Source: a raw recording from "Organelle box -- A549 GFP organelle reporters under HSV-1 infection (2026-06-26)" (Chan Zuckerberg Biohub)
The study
Live A549 human lung adenocarcinoma cells, each well carrying one GFP-tagged organelle marker (six in the set), are left uninfected or given mCherry-tagged herpes simplex virus 1 (HSV-1) at MOI 3 and imaged on a spinning-disk confocal, to record organelles during infection.

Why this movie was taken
It is one of 32 infected fields (wells B6, C6) for the CLTA marker, with 9 uninfected fields (well A6) as control; it was not chosen for what it shows. This field is from infected well B6. Top left: GFP-CLTA, a marker for clathrin-coated vesicles, as a maximum projection that may not span the cells' whole depth. Top right: label-free phase reconstructed from brightfield, one plane. Bottom left: viral mCherry, which fills infected cells, one plane. Bottom right: Hoechst (DNA), one plane. Seven frames, at 0, 3, 6, 9, 12, 15 and 18 h after virus addition; 0.352 µm per pixel. Fluorescence has fixed contrast and gamma 0.7, and bright parts can saturate; bleaching, drift and focus are uncorrected. Cells can move, divide or detach unseen between frames.

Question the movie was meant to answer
Do the CLTA signal, cell shape, DNA stain and viral mCherry change over 18 h after virus addition, and if so when, in which cells, and how do they compare with uninfected fields?

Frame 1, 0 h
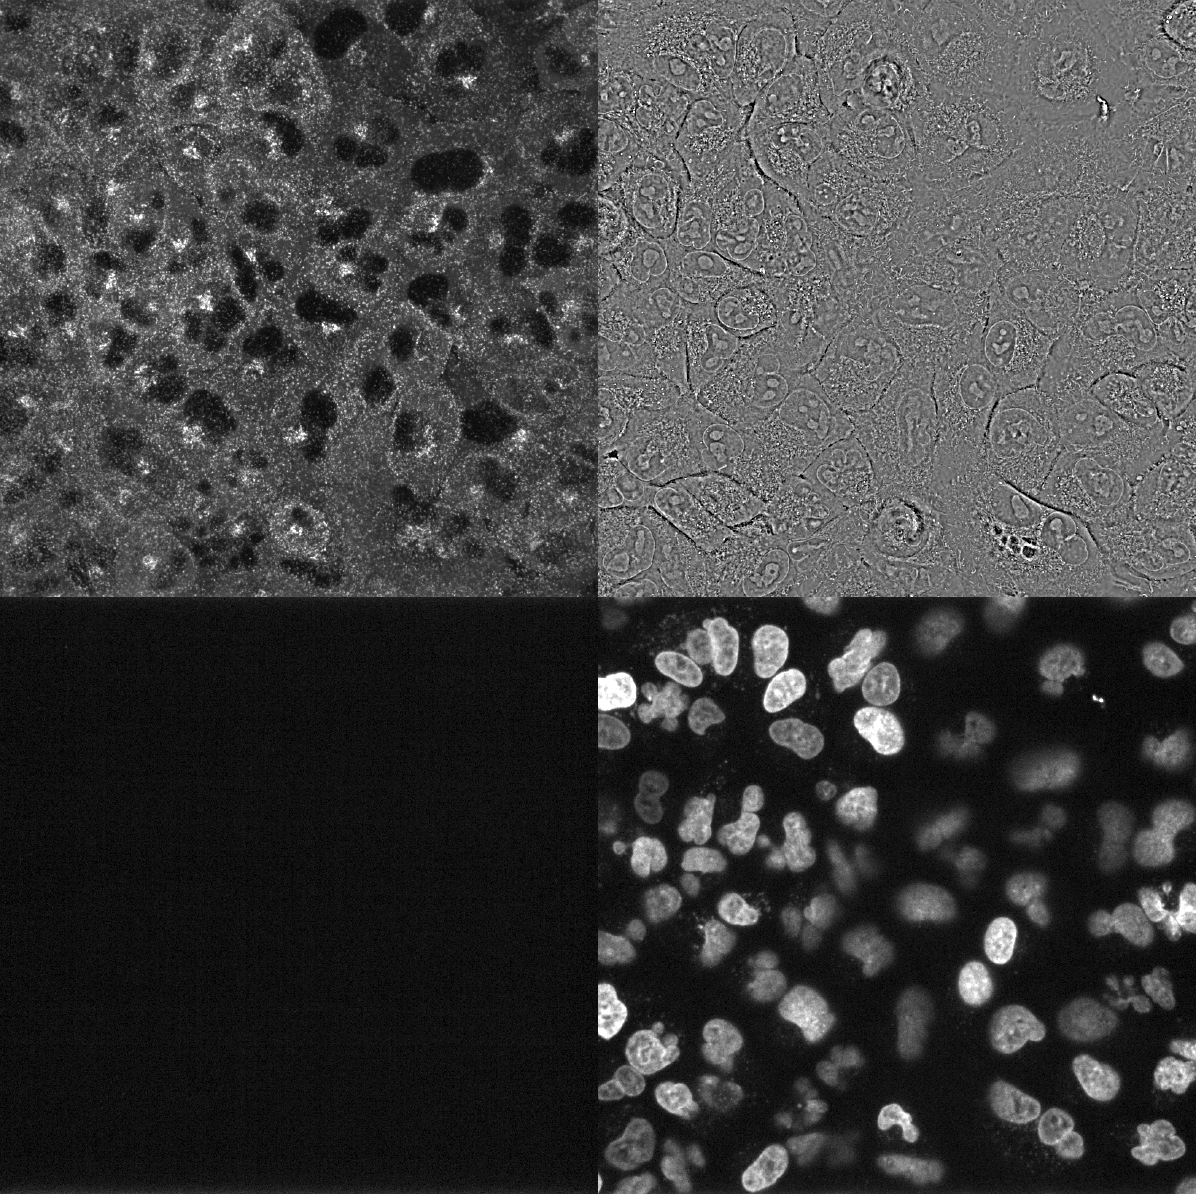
A nearly confluent sheet of A549 lung epithelial cells is at its starting point, with no sign yet of viral gene expression. Clathrin light chain A helps form the coats that pinch vesicles from the plasma membrane, endosomes and trans-Golgi network. GFP-CLTA shows both expected pools: fine puncta scattered through each cell, probably surface pits and peripheral endosomal coats, and a bright cluster beside many nuclei, probably trans-Golgi and recycling endosome coats. The nuclei exclude it and stay dark.

HSV-1 is known to deliver its DNA to the nucleus, express genes in waves, push host chromatin aside with replication compartments, and take its final envelope from trans-Golgi or recycling endocytic membranes (PMC3066548, PMC8262985), so the clathrin-rich region lies near a site the virus will use. At MOI 3, if infection is random, about 95% of cells should receive at least one infectious particle. The empty mCherry channel fits virus that has not yet made its reporter, and cannot show which cells it has entered.

Phase shows flat, spread cells with distinct nucleoli, a few rounded cells and one vacuolated cell. Many nuclei are already lobed or fragmented into small bodies. This is too early for viral replication to explain. Uninfected fields are sparser at this time and have mostly smooth nuclei, so crowding may contribute, as may earlier faulty divisions or stress. Nuclear outline alone will be a poor infection readout.

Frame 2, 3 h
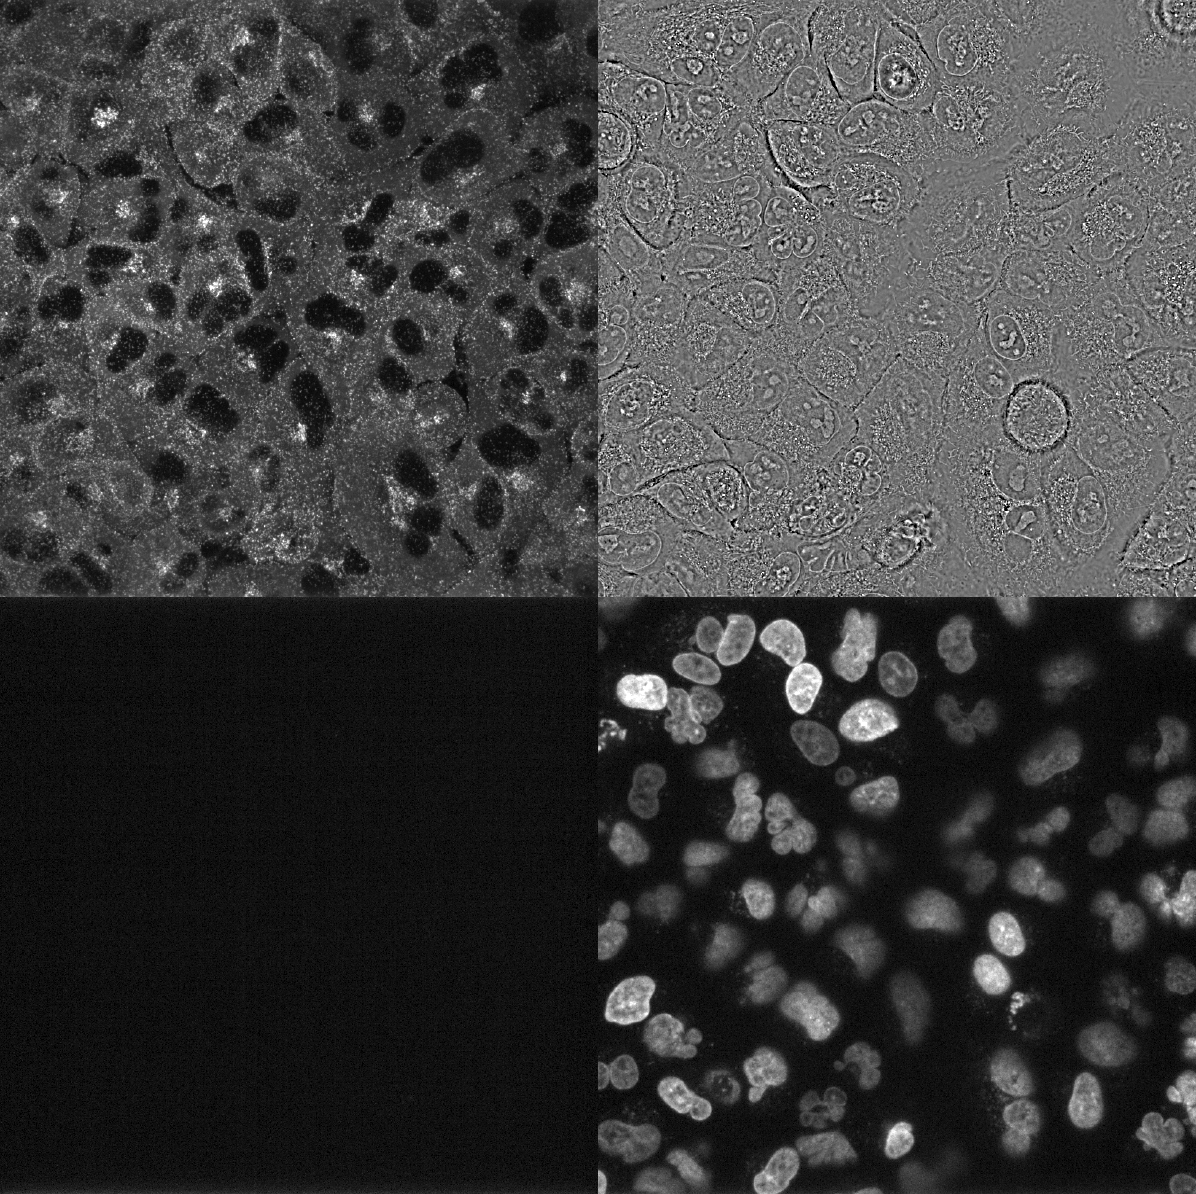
The monolayer is still in the silent part of infection: mCherry remains at background, so no cell is yet making enough viral reporter to detect. In other HSV-1 infections immediate-early genes are active by 3 h, and fluorescent protein also needs time to accumulate and mature, so viral transcription may already be under way unseen. Most nuclei keep their earlier form and chromatin texture, including the lobed ones, and none shows a convincing DNA-poor clearing of the kind a large replication compartment would make.

Clathrin traffic looks largely intact, with GFP-CLTA still in scattered puncta and juxtanuclear clusters. Puncta look somewhat fainter in places, which focus or bleaching could explain.

Cells have shifted, and narrow gaps now separate some neighbours. One cell has rounded up, with only a granular Hoechst clump at its margin, and a second at the field edge looks similar. The clump could be condensed mitotic chromosomes lying partly outside the DNA plane, or chromatin breaking up in a dying cell; one frame cannot separate these. The rounded cell still holds a CLTA cluster. Without mCherry, the rounding cannot be assigned to the virus.

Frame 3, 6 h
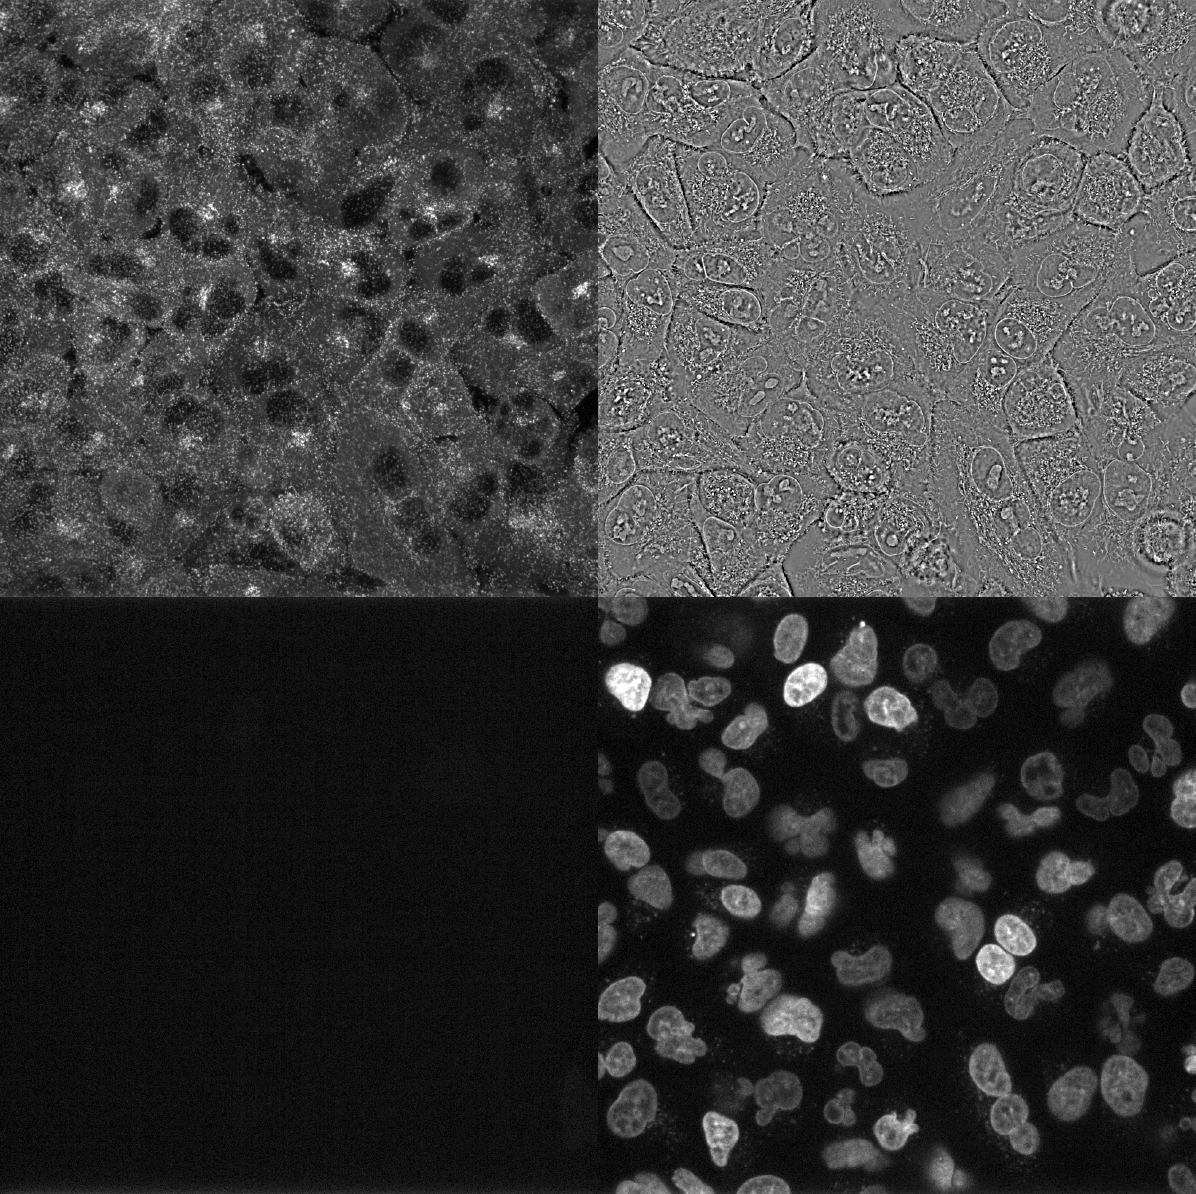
Viral gene expression is just becoming detectable at 6 h. Three cells carry very faint mCherry above background, one of them at the lower right edge of the sheet. The other two are the cells whose nuclei show the clearest chromatin change: an upper-right nucleus with several large DNA-poor areas inside a Hoechst rim, and a smaller nucleus with a dark centre. That pairing makes early replication compartments more likely than nucleoli there, although nucleoli also exclude Hoechst and the DNA plane is sharper than at 3 h. In other work compartments already occupy measurable volume at 6 h and grow over the next hours (PMC6832731). Most nuclei remain textured, and the lobed ones persist.

Clathrin still marks scattered puncta and juxtanuclear clusters, so its coats have not dispersed. Many nuclear shadows are shallower, with puncta across them; a shift in the projected depth explains this better than clathrin entering nuclei.

Cell edges are more sharply outlined and narrow gaps have opened in places, probably from mild retraction or migration. Where the cell had rounded at 3 h, a flattened cell with a lobed, multipart nucleus now sits, so that cell probably respread, perhaps after an abnormal mitosis, though a neighbour could have moved in.

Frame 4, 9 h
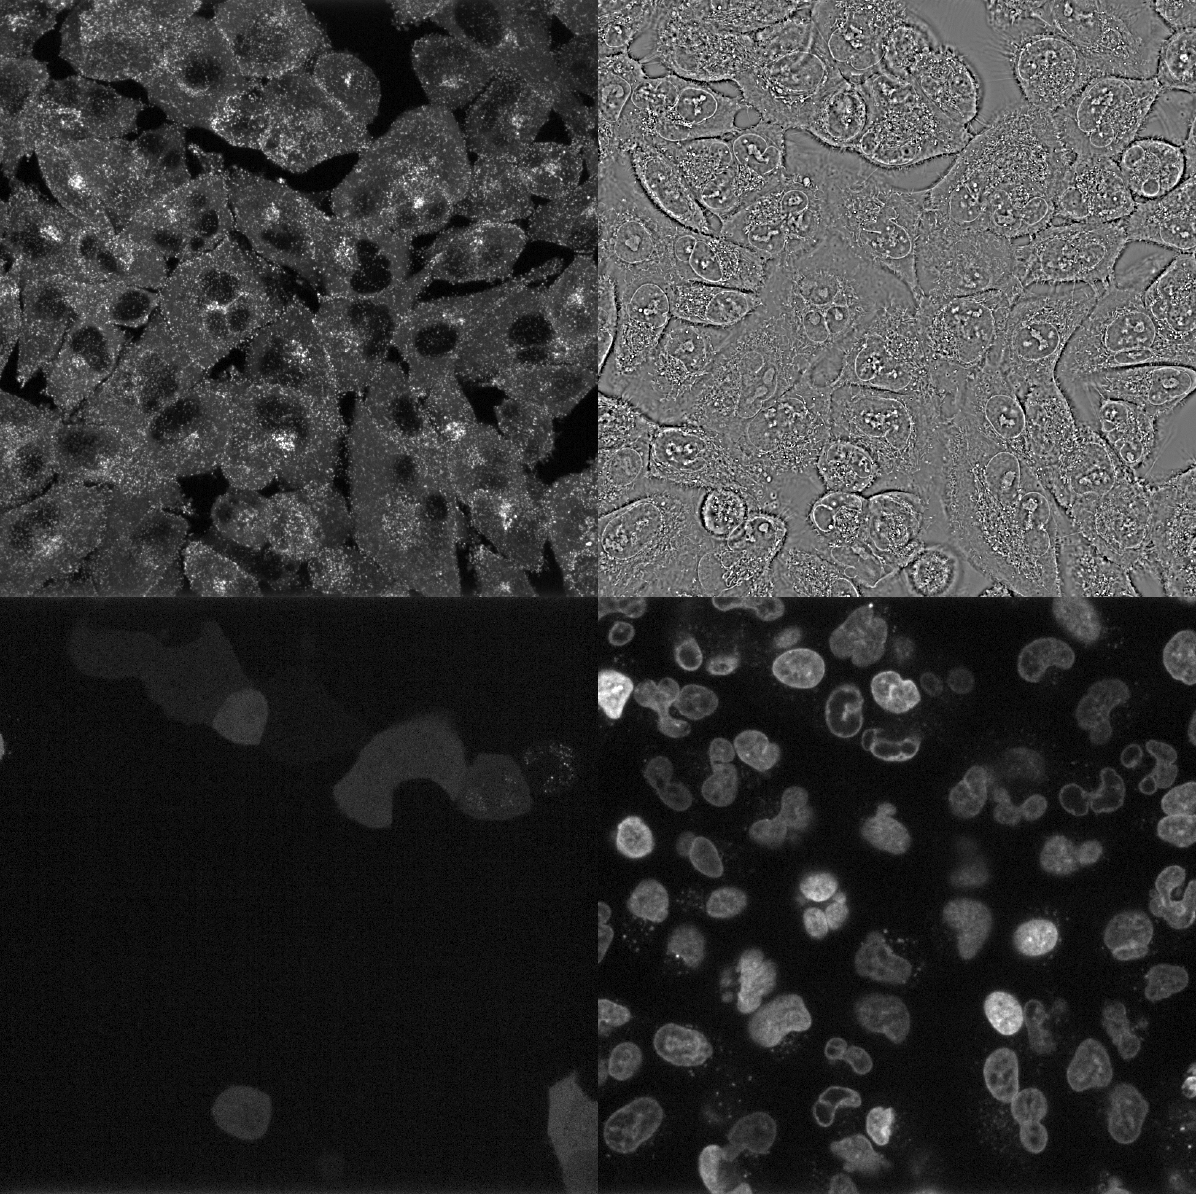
The infection is now plain: roughly eight to ten cells hold clear viral mCherry, including those barely detectable at 6 h, at different brightnesses, as if viral expression started at different times or doses. Many show a matching nuclear change. In several, including a compact upper cell, one near the bottom and one at the upper right, Hoechst has drawn back to a thin rim around a hollow, DNA-poor interior, probably where expanding replication compartments push chromatin to the envelope. About two-fifths of mCherry-positive nuclei are hollow by measurement, against about one in twenty negatives. The small nucleus with a dark centre at 6 h is now one of these, which supports an early compartment there over a nucleolus. Two upper-right neighbours also hold fine mCherry puncta, in one of them mostly over its nuclei.

Most cells remain mCherry-negative with textured chromatin, well short of the 95% expected at MOI 3, so expression lags or effective dose was lower. In Vero cells at MOI 5 most reporter onsets fell within about 5 h (PMC5671993).

Clathrin keeps its puncta and juxtanuclear clusters, even in positive cells. Wider gaps show the sheet retracting, and some cells are rounding. Uninfected sheets filled their gaps over the same hours, which points to infection of the well, yet negative cells also border the gaps, so retraction is not simply a matter of detectable reporter.

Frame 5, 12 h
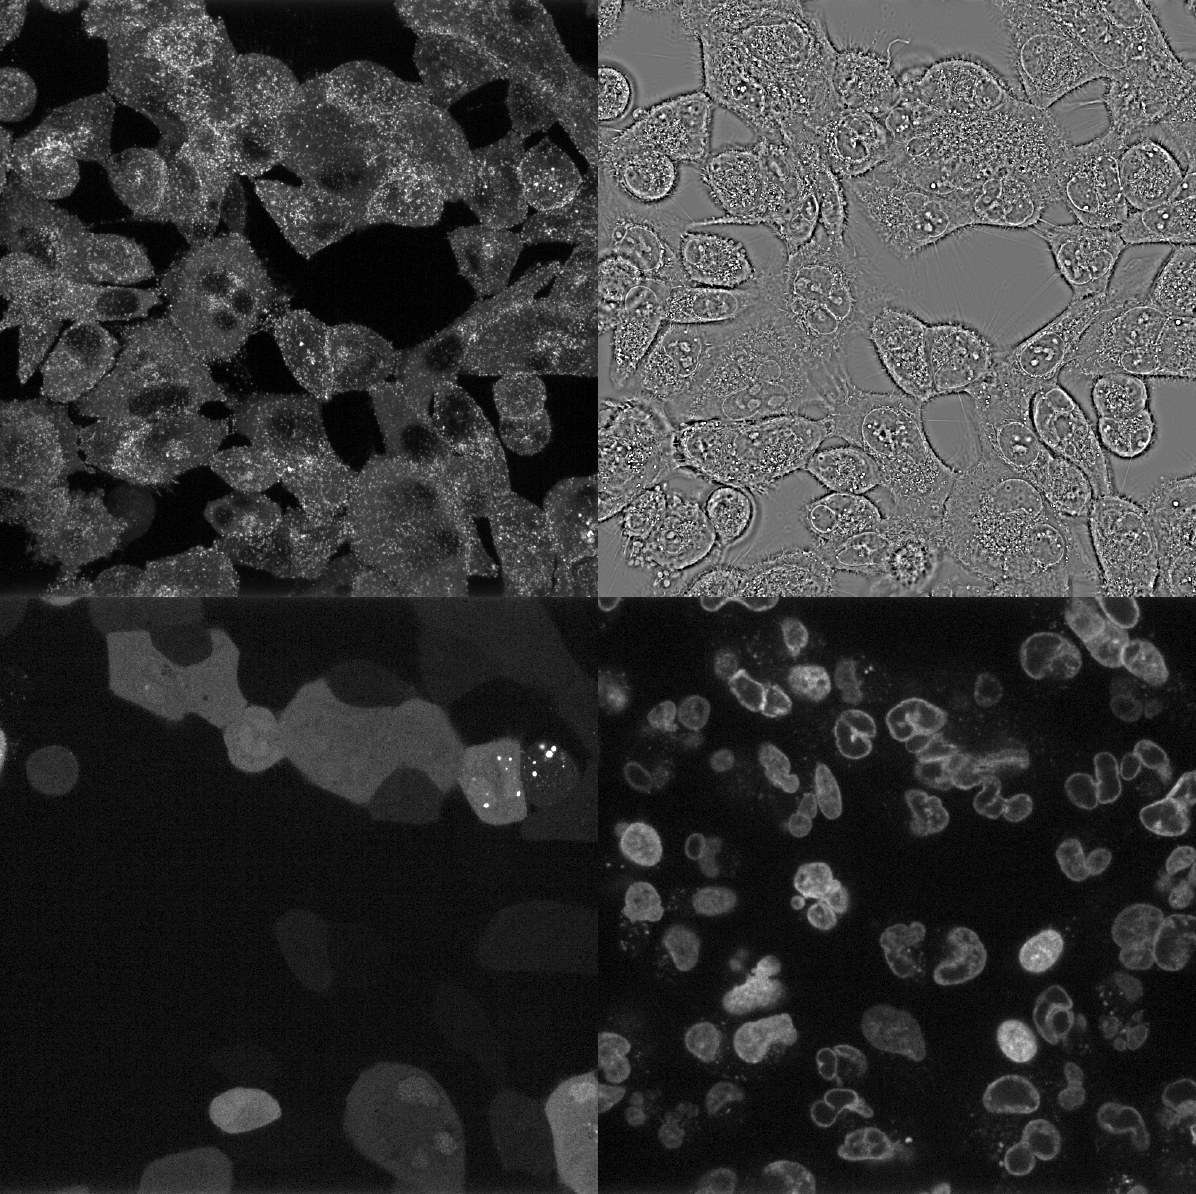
Viral expression is both rising within cells and appearing in new ones: most cells positive at 9 h now hold more mCherry, about ten more show a faint signal, and some two-fifths of nuclei now lie in positive cells. These could be slower first infections or early secondary spread. In a large cell near the bottom, mCherry is concentrated in three nuclei whose Hoechst is reduced to rims, consistent with replication compartments enlarging. The upper-right pair's puncta, present in both cells at 9 h, have become fewer and brighter.

In the upper sheet, a faint cell with a hollow nucleus and a brighter cell, separated by a gap at 9 h, are replaced by one evenly labelled, multinucleated expanse with no visible border. Virus-induced fusion is a likely cause, although overlap or unseen rearrangement remains possible.

The sheet is contracting quickly. A large hole has opened in the middle, and thin strands at its edges look like retraction fibres. Uninfected sheets close over the same hours. Some retracting or rounded cells, including a joined pair, still lack clear mCherry, so within this field retraction does not track reporter.

Clathrin puncta persist, but compact juxtanuclear clusters have loosened: their density is less than half that at 9 h, whereas uninfected cells keep theirs. Rounding or projection depth could contribute alongside Golgi or endosome reorganization, which other work reports late in HSV-1 infection (PMC7948757).

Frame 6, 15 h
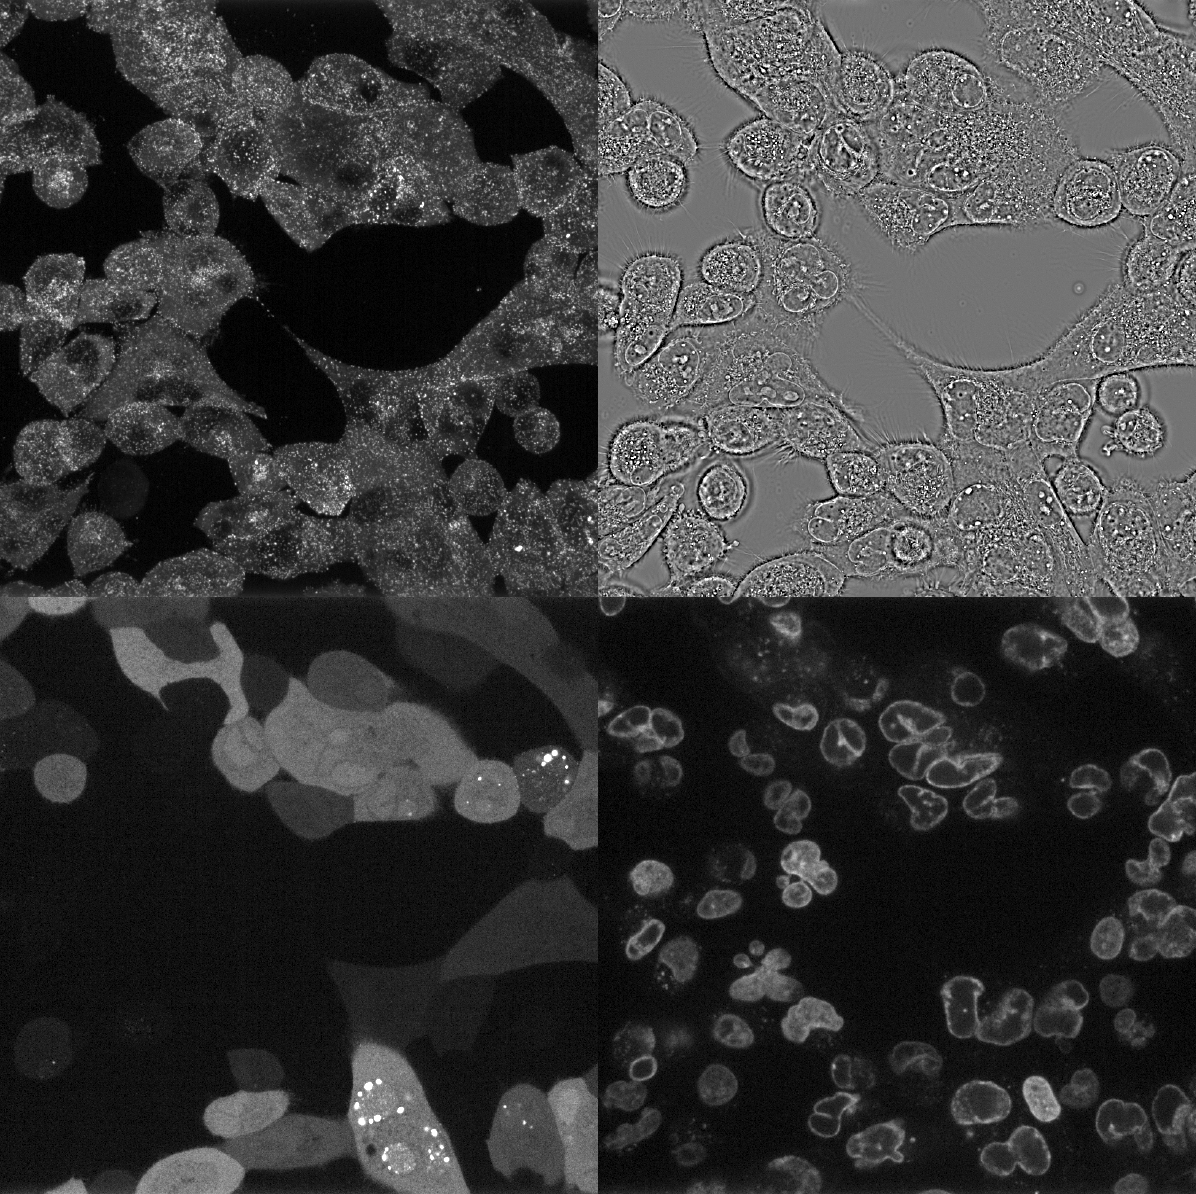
Infection is advancing within cells and recruiting more of them; about 70% of nuclei now lie in positive cells. mCherry has risen in most of these, including the large upper multinucleated cell, where several nuclei have Hoechst rims around DNA-poor interiors, some crossed by residual chromatin strands. New faint expressers include the stretched cells below the hole. A group at left-centre is still largely negative with textured nuclei, so infection remains uneven; delayed first infections or secondary spread could explain the newcomers.

The large lower cell has gained bright mCherry bodies, roughly 2 µm across, and a neighbour a few. Most line the rims of its nuclei or lie within their outlines, and dense granules edge the same nuclei in phase. They follow the reporter's enrichment in those nuclei at 12 h, so nuclear or perinuclear aggregates are likelier than lysosomes. CLTA shows no matching large structures there, though its projection samples different depths.

The sheet keeps pulling apart, leaving a thin tether across the hole. The rounded right-hand pair has separated and one is blebbing, its mCherry barely at the detection limit.

Clathrin puncta persist, while compact clusters remain scarcer than at 9 h. One left-centre negative cell shows a juxtanuclear cluster among its nuclei, so cells without detectable reporter can keep that organization.

